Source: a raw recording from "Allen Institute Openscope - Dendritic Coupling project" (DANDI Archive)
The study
Awake, head-fixed mice, free to run on a wheel, watch Gabor-patch sequences or natural movies whose habitual patterns are violated in later sessions. Two depths of visual cortex are imaged at once to ask whether coupling between apical dendrites and cell bodies depends on how well visual input matches predictions.

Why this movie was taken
It samples a session with reversed movies in a female mouse, 120 days old (Rbp4-Cre;Camk2a-tTA;Ai93), primary visual cortex. Layer 5 pyramidal neurons express GCaMP6f (brighter when calcium rises with activity). Left panel: nominal depth 8 µm, aimed at apical dendrites; right: 344 µm, aimed at cell bodies. Contrast is fixed but set separately; a bright cell can ghost at the same spot in the other panel. Two-photon, 38.1 Hz, 8 raw frames averaged per frame (about 0.21 s), lightly smoothed, motion-corrected by the authors; 0 to 29.84 s. Scale not recorded. Stimuli: 'Touch of Evil' reversed 0.8–9.8 s; 'flower' reversed then forward 10.8–19.8 s; 'flower' forward 20.8–29.8 s; blank screen between. Recorded running speed is 0 throughout.

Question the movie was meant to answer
When and where does calcium change in each plane, and does it relate to the other plane or to the movies shown?

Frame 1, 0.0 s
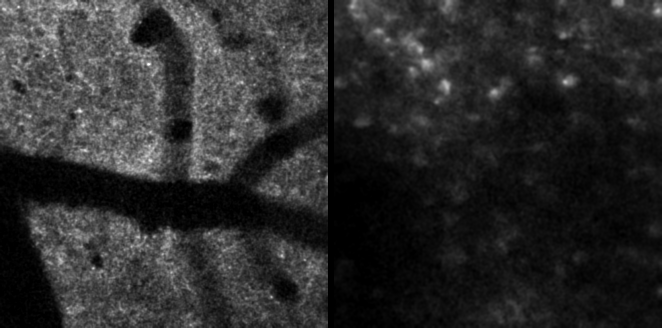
Layer 5 pyramidal neurons span the cortex: their cell bodies sit deep, while each sends an apical dendrite up to branch into a tuft in layer 1. From other work, basal dendrites near the soma receive much local and feedforward input, whereas tufts receive much feedback from higher areas. Sodium spikes can travel up the trunk, and calcium spikes in the apical dendrite can drive bursts at the soma. GCaMP6f reports the calcium entering during such events, so the two planes test how tightly the compartments are coupled as familiar movies are played reversed.

The mouse is now stationary before a blank screen, so any activity is ongoing rather than evoked by these clips. In the superficial plane, tuft branches intermingle as a fine, grainy neuropil with scattered bright points, interrupted where blood vessels, which lack the sensor, run through it. In the deep plane, a few compact, soma-sized patches stand out, mostly in the upper part, and are probably cell bodies, or trunks in cross-section, with raised calcium or strong expression. One frame cannot separate these. The dim tissue deeper in that field may be quiet, or shaded by the large vessel overhead, which absorbs and scatters light.

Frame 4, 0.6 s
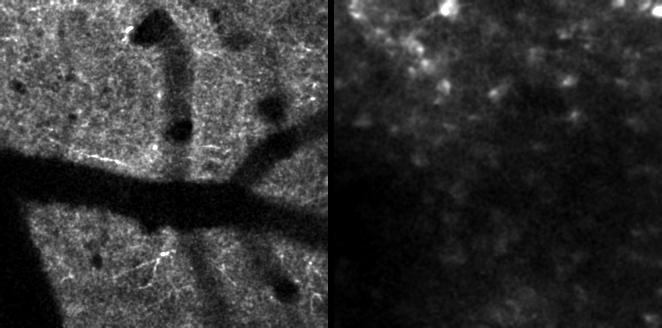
A burst of calcium sweeps through layer 5 dendrites while the screen is still blank, so it is probably spontaneous network activity rather than a response to the first clip. A few points begin to brighten at 0.4 s, and by 0.6 s tuft segments stand out on both sides of the large vessel, including a forked branch below it and a beaded stretch along its upper edge. Calcium rises along whole connected branches rather than at single spines, which suggests a regenerative event, either local dendritic spikes or somatic spikes travelling up the trunk.

The deep plane joins in over the same interval: a compact, probable soma with a thin process flares at the upper edge, and another at the upper corner. Both compartments are therefore active together, but at this sampling the order is unresolved, and nothing shows that these somata own the lit tufts. Most of the deep patches seen earlier barely change, so their brightness may largely be baseline fluorescence.

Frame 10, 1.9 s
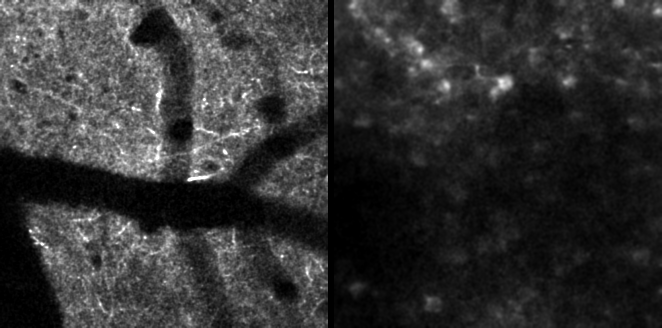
Layer 5 calcium events are brief and involve different cells each time. The first burst decays within about half a second, with the forked branch nearly gone by 0.8 s and the beaded stretch by 1.3 s, in keeping with GCaMP6f's fast decay. As the reversed clip begins, one deep soma near the upper corner brightens at 1.1 s and peaks at 1.3 s. The tufts are not silent: a short branch lights up at 1.3 s, then a long branch and several segments at 1.5 s, all different from those of the first burst.

A broader burst crowns this build-up. A segment beside the large vessel brightens at 1.7 s, and by 1.9 s many tuft branches on both sides of it are lit, along with a deep soma and a thin process beside it, probably a dendrite. That soma sits where the tuft plane shows vessel, so it is unlikely to be a ghost. This again looks like shared activity, with ownership unknown. Activity that builds from about 0.3 s and peaks 1.1 s after clip onset could be a visual response: in earlier sessions from this mouse, tuft calcium rose about 0.5–1.1 s after most clip onsets. One presentation cannot exclude spontaneous activity, like the first burst.

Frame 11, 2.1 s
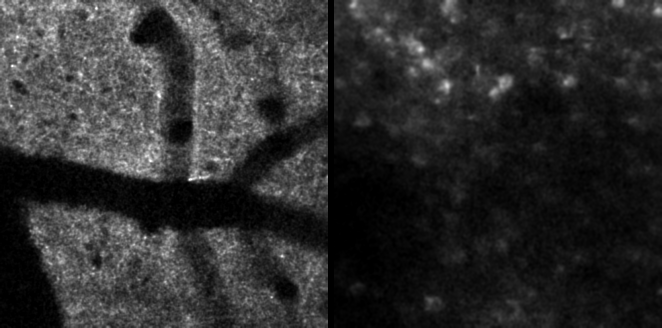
The second burst of calcium is already collapsing in both compartments, so it was probably a brief volley rather than sustained firing. Within about 0.2 s, most tuft branches keep less than a fifth of their added signal, including those across the large vessel, and the long ones beside the penetrating vessel largely sink back into the neuropil. The segment at the large vessel's edge, among the first to light up, still holds about two fifths and outlasts the rest. It may have admitted more calcium through stronger or repeated spiking, or may simply be a thicker dendrite that clears calcium more slowly.

Below, the probable soma keeps about half of its rise, and its neighbouring thin process has largely faded. The parallel decline fits a shared event, without proving that these compartments belong to the same cells.

The faster loss in tufts and thin process than in the soma fits other work in this cell type, where calcium signals decay more slowly in the soma than in the dendrites (PMC6974354). The penetrating vessel keeps its width throughout, so nothing points to a focus shift.

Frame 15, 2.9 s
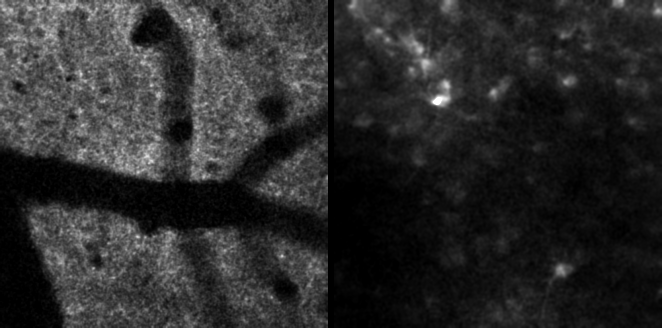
Layer 5 activity now shifts to a few deep cells while the tuft plane stays quiet, unlike the two earlier bursts that lit both compartments. A probable soma beside a persistently bright neighbour starts to brighten at 2.7 s and is intense by 2.9 s. A second, far from it in the dim tissue, is faint at 2.7 s and then stands out with a thin process, probably a dendrite. Their calcium is still climbing, probably from spikes arriving in quick succession, since the rise continues across frames.

At most a faint patch, probably a ghost, lies over the first soma, and none over the second. The tuft segment at the large vessel's edge was dark by 2.3 s, and only an isolated bright point persists near the lower vessels. Somatic spikes may therefore be failing to invade the tufts strongly, or these cells' tufts lie outside the field. Failure would not be unusual: in other V1 layer 5 neurons, about 40% of somatic calcium transients fade before reaching the apical tuft (PMC6974354). About two seconds into the reversed clip, the near-synchrony could reflect shared visual drive, but one presentation cannot separate that from chance.

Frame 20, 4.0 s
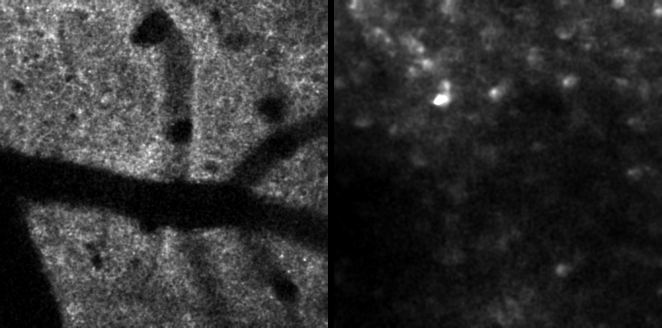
Two deep layer 5 cells finish separate calcium events, and the tuft plane shows no matching burst. The isolated lower soma peaks near 3.2 s with its thin process lit, then dims steadily until the process has gone, as expected when a short spike train stops. The cell in the bright pair keeps rising to about 3.4 s, when faint processes radiate from it, probably proximal dendrites filled by the same spikes. It then declines but is still bright at 4.0 s, perhaps because it fired longer, while its neighbour in the pair stays steady. Two other probable somata, another upper cell and one near the far edge, brighten only now.

The compact point that peaks in the superficial plane at 3.4 s lies within about a soma's width of the bright cell and rises and falls with it, so it is most likely a ghost. A thin beaded branch nearby, brighter at 3.6–3.8 s, is not at a soma's position and may be real, local dendritic activity. The staggered timing argues against one shared visual drive.

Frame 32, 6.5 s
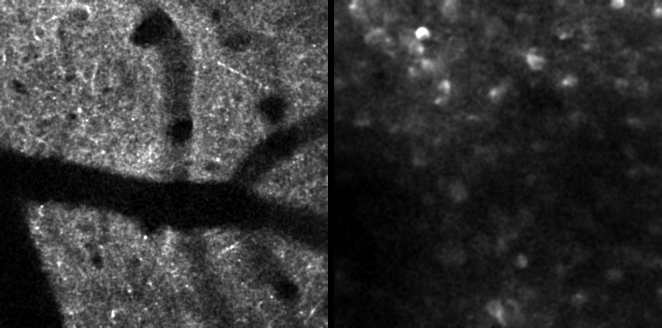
Layer 5 fires two more bursts that engage both compartments, with over a second of near quiet between them. At 4.2 s many tuft branches light up within one 0.2 s step, beside the penetrating vessel and across the tissue on either side of it, as an upper soma and the far-edge soma peak below. The branches lose about half their signal by 4.4 s and most of it by 4.6 s, while the far-edge soma fades more slowly. The strongly active cell of the bright pair sinks below its steadier neighbour by about 5.0 s, as expected once spiking stops and calcium is cleared.

At 6.1 s scattered tuft points brighten, including some beside the penetrating vessel, while deep somata are little changed. By 6.3 s one round upper soma is already near its peak, yet a broad set of tuft branches, among them a long, straight, beaded one, lights up only at 6.5 s, when a second deep cell flares. Neither compartment clearly leads, and ownership is unknown. The round soma has at most a faint ghost and the second no obvious one. At 3.4 and 5.7 s into the clip, visual drive remains possible but unproven.

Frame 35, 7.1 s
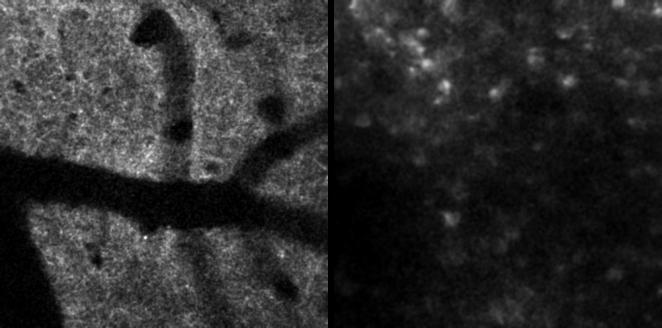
The burst near 6.5 s ends first in the tufts and then in the cell bodies, while one deep cell fires late. By 6.7 s most tuft segments have dimmed, with the long, straight branch reduced to a faint row of beads, and by 6.9 s they have merged back into the neuropil. The round soma in the upper part stays bright through 6.7 s, and the second flaring cell appears to peak then; both fade by 7.1 s. Thin branches probably clear calcium faster because of their high surface-to-volume ratio, so the earlier tuft decay does not by itself show that dendrites drove the somata.

As these cells fade, a soma in the dim tissue brightens at 6.9 s and is still lit at 7.1 s, with no matching tuft event or obvious ghost. Its spikes may not invade the imaged tufts strongly, or its tuft lies elsewhere. One tuft point at the lower edge of the large vessel behaves differently from the branches: it switched on at 6.1 s, with the first tuft points, and still shines at 7.1 s. It is probably a small site that holds its calcium for longer, though what structure it belongs to cannot be seen.

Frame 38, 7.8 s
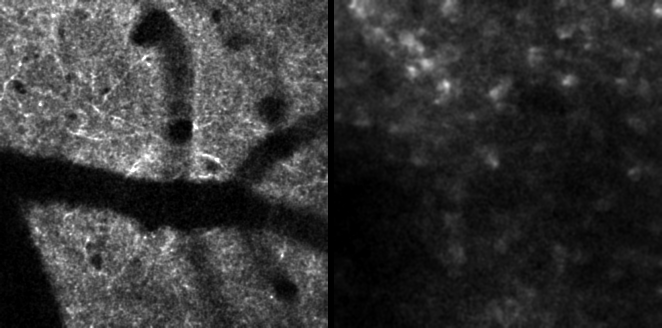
Layer 5 tufts fire a fifth burst, and many branches are lit before most deep cells respond, the clearest imbalance between the two compartments so far. The late-firing soma in the dim tissue loses its calcium by 7.6 s and the tufts are quiet, apart from a few faint points. Within the next 0.2 s, long branches light up on both sides of the large vessel, including an arc beside a small vessel. Signal along whole branches fits dendritic spikes or backpropagating somatic spikes, possibly driven by shared layer 1 input.

Below, only a few dim, probable somata brighten, including the far-edge cell, and one is partly aligned with a lit tuft segment, so crosstalk is possible. The parent somata may lie outside this field, or deep calcium may lag or be harder to detect: other work in these neurons finds that calcium signals rise more slowly in the soma than in the dendrites (PMC6974354).

The tuft point at the large vessel's lower edge is only now fading, about a second and a half after it switched on. At 7.0 s into the clip, visual drive remains unproven.

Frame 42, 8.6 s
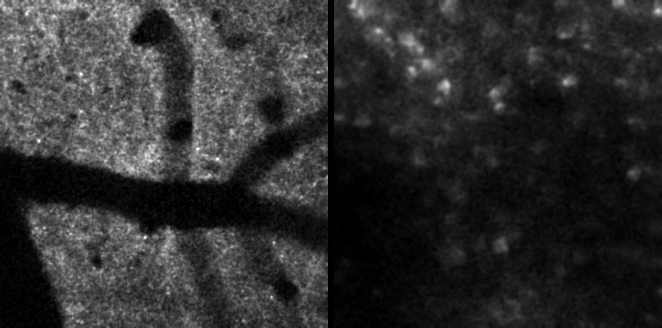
The fifth burst engages both compartments: tuft calcium peaks at 8.0 s, when many more branches light up on both sides of the large vessel and several deep cells flare. One upper soma becomes intense, a far-edge soma brightens clearly, and neither has an obvious ghost. Many tuft branches were already lit 0.2 s earlier, when the far-edge soma had only begun its rise. That could be a dendritic lead, but calcium builds more slowly in large somata and no branch can be traced to these cells.

Most tuft signal collapses by 8.2 s, while the far-edge soma fades more gradually and is still visible at 8.6 s. An arc near a small vessel still holds about half its signal at 8.2 s and an edge branch stays lit to 8.4 s, so decay differs among dendrites.

By 8.6 s the tufts are quiet as a soma in the dim tissue brightens, another late, apparently uncoupled event like that at 6.9 s.

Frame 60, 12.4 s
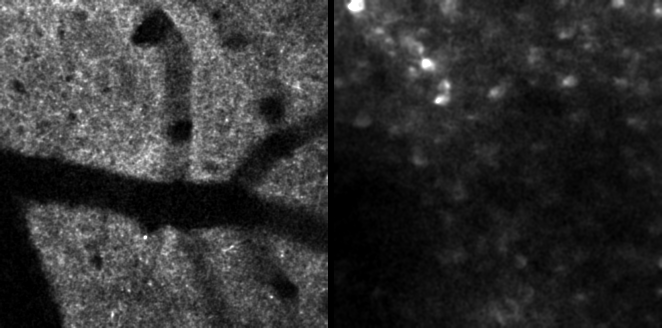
Layer 5 settles as the first clip ends, then a few deep cells fire strongly once the reversed flower movie begins. Late in the first clip, at 9.0 s, the cell of the bright pair that fired near 3 s flares for a single step. The late-firing soma in the dim tissue has faded by 9.9 s, and around the blank only scattered tuft points brighten, at 9.9 s, without a matching deep event.

The same pair cell stays at baseline until 10.7 s, is bright at 10.9 s and peaks near 11.4 s, while a dim soma below it brightens modestly. With the clip starting at 10.8 s, an onset response is plausible, but one trial cannot exclude spontaneous firing. A neighbouring cell follows at 11.6–11.8 s with a straight process, probably a dendrite, lit from its soma; both decline by 12.4 s as a corner soma flares. This staggering looks like sequential recruitment rather than one shared volley.

The tufts respond sparsely: one short branch at 11.6–11.8 s, then separate points and small segments at 12.2–12.4 s. None aligns with the bright somata; faint patches close to the two brightest cells follow their calcium, as ghosts would. Strong somatic calcium again occurs without a broad tuft burst.

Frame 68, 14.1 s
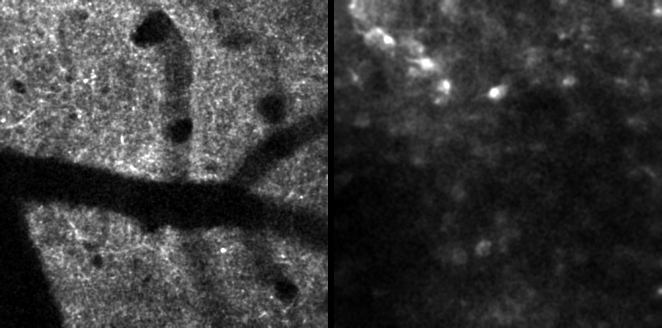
Layer 5 relaxes for about 1.5 s, then fires a sixth burst that engages tufts and cell bodies together. The corner soma and the cells active since clip onset lose calcium by about 13.4 s, and the tufts show only scattered points through 13.9 s.

By 14.1 s, a curved branch near the field's edge, short segments and a thin branch below the large vessel are lit. Several upper somata flare too: one toward the corner, the cell that fired at 11.6–11.8 s, another set apart with a short process, and the bright pair's steadier member, so that member's brightness is not purely baseline. In the dim tissue, faint rings appear, as expected of somata because GCaMP6f is largely excluded from the nucleus.

No obvious ghost explains the main signals. Both planes rise within one 0.2 s step, so no dendritic lead is visible here, and ownership remains unknown. Occurring 3.3 s into the clip, the burst could be visually driven, but it resembles the spontaneous first one. The long-lasting tuft point at the large vessel's lower edge switched on again at 12.2 s and then dims over more than a second, as it did after 6.1 s.

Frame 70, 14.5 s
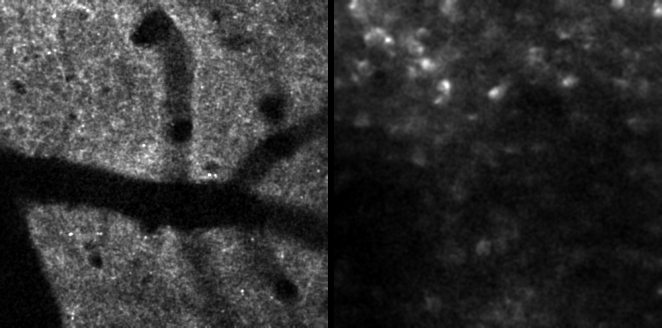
The sixth burst falls away quickly in the tufts but winds down gradually in the cell bodies, the same order as after 6.5 s. By 14.3 s most lit tuft segments, including the branch below the large vessel, have lost more than half of their signal; the curved edge branch holds on a little longer and is gone by 14.5 s. The upper soma and the cell set apart with a short process are only partly dimmer and stay visible at 14.5 s. The bright pair's steadier member holds its calcium to 14.3 s before dimming, probably because it fired slightly longer. As its signal falls, it shows a brighter curved rim, in keeping with a nucleus that largely excludes GCaMP6f.

This ordering fits faster calcium clearance in thin dendrites. New activity is slight by 14.5 s: a faint ring-shaped soma among the upper cells, and tuft points along the large vessel's edge and below it, without whole branches. These may be small local dendritic signals, but could include noise, and nothing links them to the clip.

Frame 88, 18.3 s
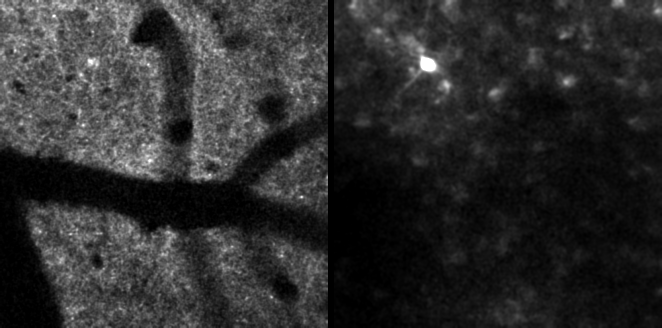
Layer 5 stays near baseline for almost four seconds, then one deep cell fires hard while the tufts show no matching burst. Through 17.7 s most upper somata hold steady, and the tufts show only scattered points and a few short segments. If the movie turns forward midway, near 15.3 s, the switch evokes no population response: one far-edge soma flares at 15.5 s and decays over half a second, with a couple of short tuft segments below the large vessel, and a short branch there lights for one step at 16.2 s.

At 18.1 s a soma has risen from baseline within one 0.2 s step, and it is near maximal by 18.3 s. It is not the active member of the bright pair but the neighbouring cell that fired at 11.6–11.8 s. Calcium again fills thin, straight processes leaving it, probably dendrites invaded by a strong, high-frequency spike train. The cells around it barely change, so the drive is selective.

The tuft plane's one new compact spot lies close to this soma and follows its calcium, so it is most likely a ghost. The cell's own tuft may lie outside the field or be only weakly invaded. Its two events fall in the same clip, one early and one late, so they cannot show whether it follows a particular scene.

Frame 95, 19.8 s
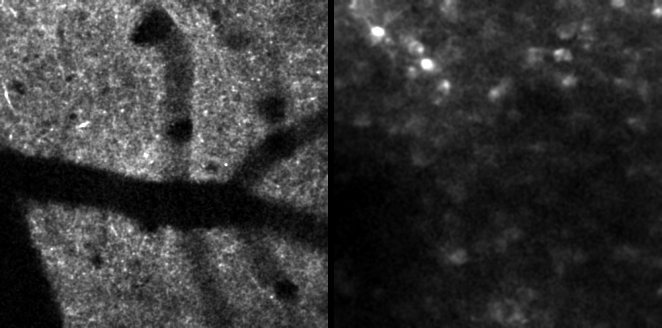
Layer 5 first lets one cell's strong calcium event run down, then fires a seventh burst that engages both compartments. The intense soma loses signal in its thin processes by about 18.9 s but is still bright at 19.8 s, as expected if narrow dendrites clear calcium faster than the soma. The compact tuft-plane spot close to it fades too, which supports the ghost reading. A ring-shaped soma touching it brightens briefly at 18.5 s, a cell farther along follows at 18.7–18.9 s, and a small neighbour on its other side flares for one step at 19.1 s, so recruitment is again sparse and staggered.

At 19.8 s, a curved branch near the field's edge, a corner branch and a short segment light up together. Below, an upper corner soma flares, with weaker rises in far-side upper somata and one in the dim tissue. None of these somata aligns with the lit branches, so ghosting is unlikely. Both planes rise within one step, leaving their order unresolved. The burst coincides with the clip's end, too close to call an offset response.

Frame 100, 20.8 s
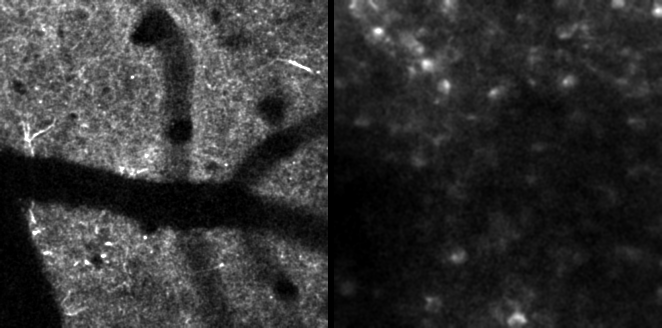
Layer 5 completes its seventh burst, the broadest of the recording so far, and then recruits a different set of tufts, all while the screen is blank. Tuft calcium peaks at 20.0 s, when long branches light up on both sides of the large vessel. The upper corner soma intensifies, and a soma in the dim tissue, not the isolated cell active near 3 s, brightens with a short process. The brightest branches still hold about half of their signal at 20.2 s and are mostly gone by 20.4 s, whereas both somata fade more slowly, again fitting faster clearance in thin dendrites.

An eighth event follows at once. By 20.6 s a forked branch near the field's edge lights up, with segments across the vessel that rise with it and may belong to the same tuft, and a distant branch near a small vessel joins them. These strengthen through 20.8 s, suggesting repeated dendritic spikes. Below, a soma at the lower edge rises from 20.4 s and peaks at 20.8 s in step with the forked branch, without an obvious ghost; ownership remains unknown.

Because this event begins before the forward clip, it is unlikely to be an onset response. It could be spontaneous or a delayed offset response.

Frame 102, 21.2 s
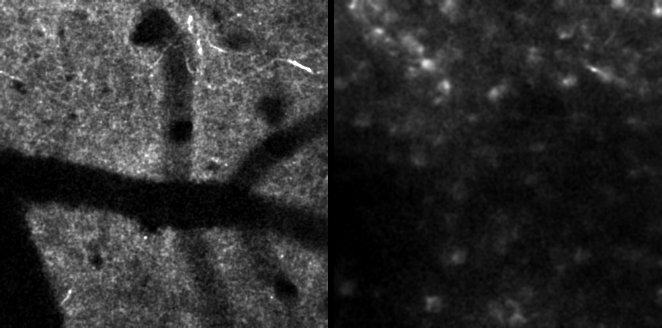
Layer 5 activity passes from one set of tufts to another as the forward clip begins. The forked branch and the segments across the large vessel keep about half of their calcium at 21.0 s and merge into the neuropil by 21.2 s. The lower-edge soma dims to a faint ring over the same steps, consistent with a shared event, though ownership remains unproven.

Meanwhile, a beaded branch beside the penetrating vessel lights up at 21.0 s, joined by long, thin branches by 21.2 s. One runs toward the branch near the small vessel, which has stayed bright since before the clip, so repeated spikes may be reaching more of one tuft, although separate neurons lying close together would look the same.

Below, two other somata, one near the lower edge and one near the upper corner, begin to rise at 20.8 s and peak at 21.0 s. A thin process, probably a dendrite, also brightens, without a clearly flaring soma; it is offset from the similar bright tuft branch and rises later, so ghosting is unlikely. Both compartments therefore gain new members within 0.2–0.4 s of clip onset. An onset response is possible, but activity was already high before the clip, and one presentation leaves chance open.

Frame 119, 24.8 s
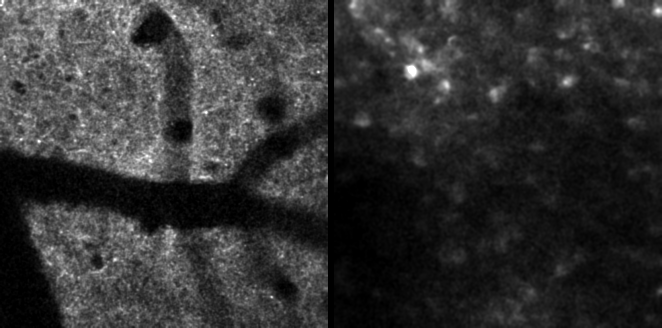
Layer 5 drops back to sparse activity, then recruits a few deep cells one after another during the forward clip. The bright tuft branches and the deep thin process lose their calcium by 21.9 s, and both planes are near baseline at 22.5 s. A soma at the field's edge then flares at 22.7 s and fades over about half a second, with no tuft event.

At 22.9–23.1 s a short tuft segment lights up beside the penetrating vessel, probably part of the beaded branch seen at 21.0 s, with a smaller segment nearby. A far-side upper soma flares with short processes in the same frames, but it lies away from both, so a shared cell is unproven. All fade by 23.5 s.

Another edge soma brightens from 23.7 s and one in the upper corner from 24.2 s, and a thin, straight tuft branch lights up at 24.4 s without an obvious partner below. At 24.8 s a small cell becomes intense; it is the one that flared briefly at 19.1 s beside the strongly active soma of 18.3 s, not that soma itself. It leaves at most a faint ghost, and the tufts show only scattered points. Strong somatic firing thus occurs again without a broad tuft burst, and the staggered timing argues against one shared visual drive.

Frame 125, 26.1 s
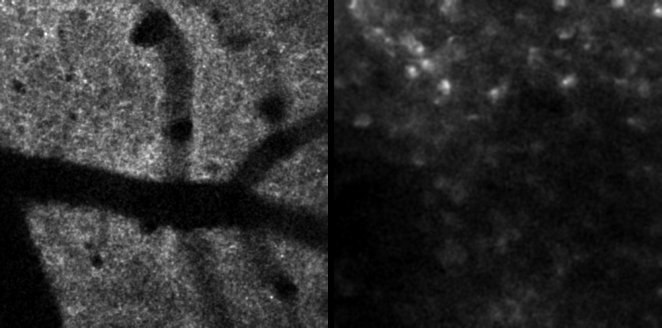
One deep layer 5 cell holds its calcium high and then falls back, while the tufts again show no broad burst. The soma that was intense at 24.8 s stays near maximal through 25.4 s, dims at 25.6 s and by 25.8 s has lost most of its rise. A plateau that long, given GCaMP6f's fast decay, probably reflects spikes that kept arriving for about half a second, although the fixed contrast may clip its true peak. Its steady neighbours barely change, so the drive was selective.

The isolated lower cell with the thin process brightens briefly at 25.0 s, as a short tuft branch near the field's edge lights up. Both fade by about 25.4 s, but they lie far apart, so a shared cell is unproven. A soma at the upper edge then flares at 25.4–25.6 s and fades through 26.1 s. A small cluster of tuft points brightens near 25.6 s, in step with it but far from it, and lingers weakly at 26.1 s; it may be local dendritic activity or part of that cell's tuft. With the forward clip still playing, nothing here resembles a population response to it.

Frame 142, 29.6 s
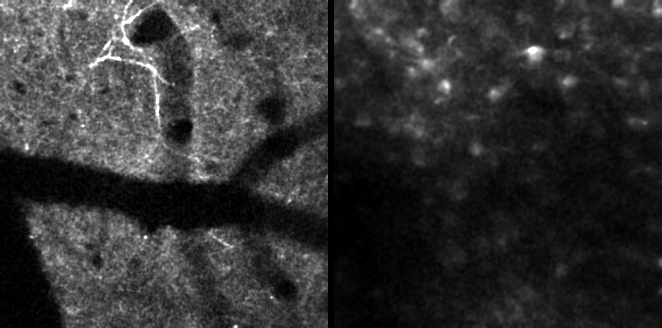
Layer 5 stays sparse for about three seconds, then fires a ninth event that engages both compartments. From 26.5 s the isolated lower cell flares with its thin process lit, while two upper somata and a process at the lower edge brighten briefly; the process of the lower cell fades by 27.3 s and its soma more slowly, again fitting faster clearance in thin dendrites. As that soma declines, a long, straight tuft branch below the large vessel lights for about one step at 27.1 s. The bright pair's steadier member becomes intense at 27.5–27.7 s and returns to its usual level by 28.4 s, with a short tuft segment far from it at 27.7–27.9 s. An edge soma follows at 28.8 s. At 29.2–29.4 s short tuft branches and a soma in the dim tissue rise together.

By 29.6 s calcium fills a connected set of branches beside the penetrating vessel, probably one neuron's tuft, which fits a dendritic calcium spike or strong invasion by somatic spikes. It rises within one 0.2 s step, and the vessel keeps its width, so nothing points to a focus shift. Below, one upper soma flares with thin processes. It does not align with the lit tuft, so ghosting is unlikely, but ownership is unknown. Arriving 8.8 s into the clip, the event is neither an onset nor an offset response.

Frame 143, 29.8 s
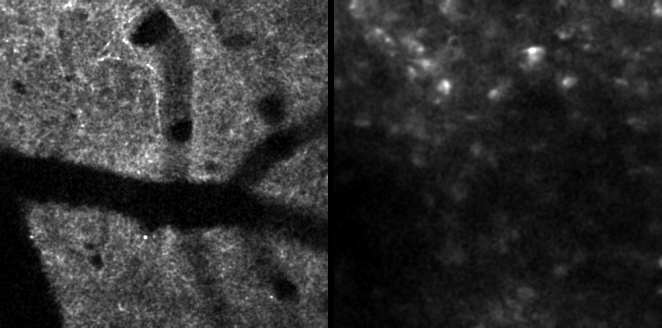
Layer 5's ninth event is already collapsing as the recording ends, and the tuft again loses calcium faster than the cell body. Within about 0.2 s, the connected branches beside the penetrating vessel shrink to a dim, broken row of beads with roughly a third to two fifths of their signal, and small side branches on the vessel's far side keep only about a sixth. The short segment below the large vessel disappears too. In the deep plane, the upper soma dims much less and stays bright, while its thin processes largely fade.

That pattern fits one brief spike volley followed by quicker clearance in thin dendrites. The penetrating vessel's outline holds steady, so there is no sign that the branches simply left focus.

Across the recording, broad tuft events came with some somatic activity, but strong somatic events often lacked a visible tuft partner. The same asymmetry is known within single V1 layer 5 neurons, where about 40% of somatic transients fade before the apical tuft but few tuft transients occur without the soma (PMC6974354). Bursts occurred during blanks and clips alike, so this single run shows partial co-activity between compartments, with neither traced ownership nor clear locking to the movies.

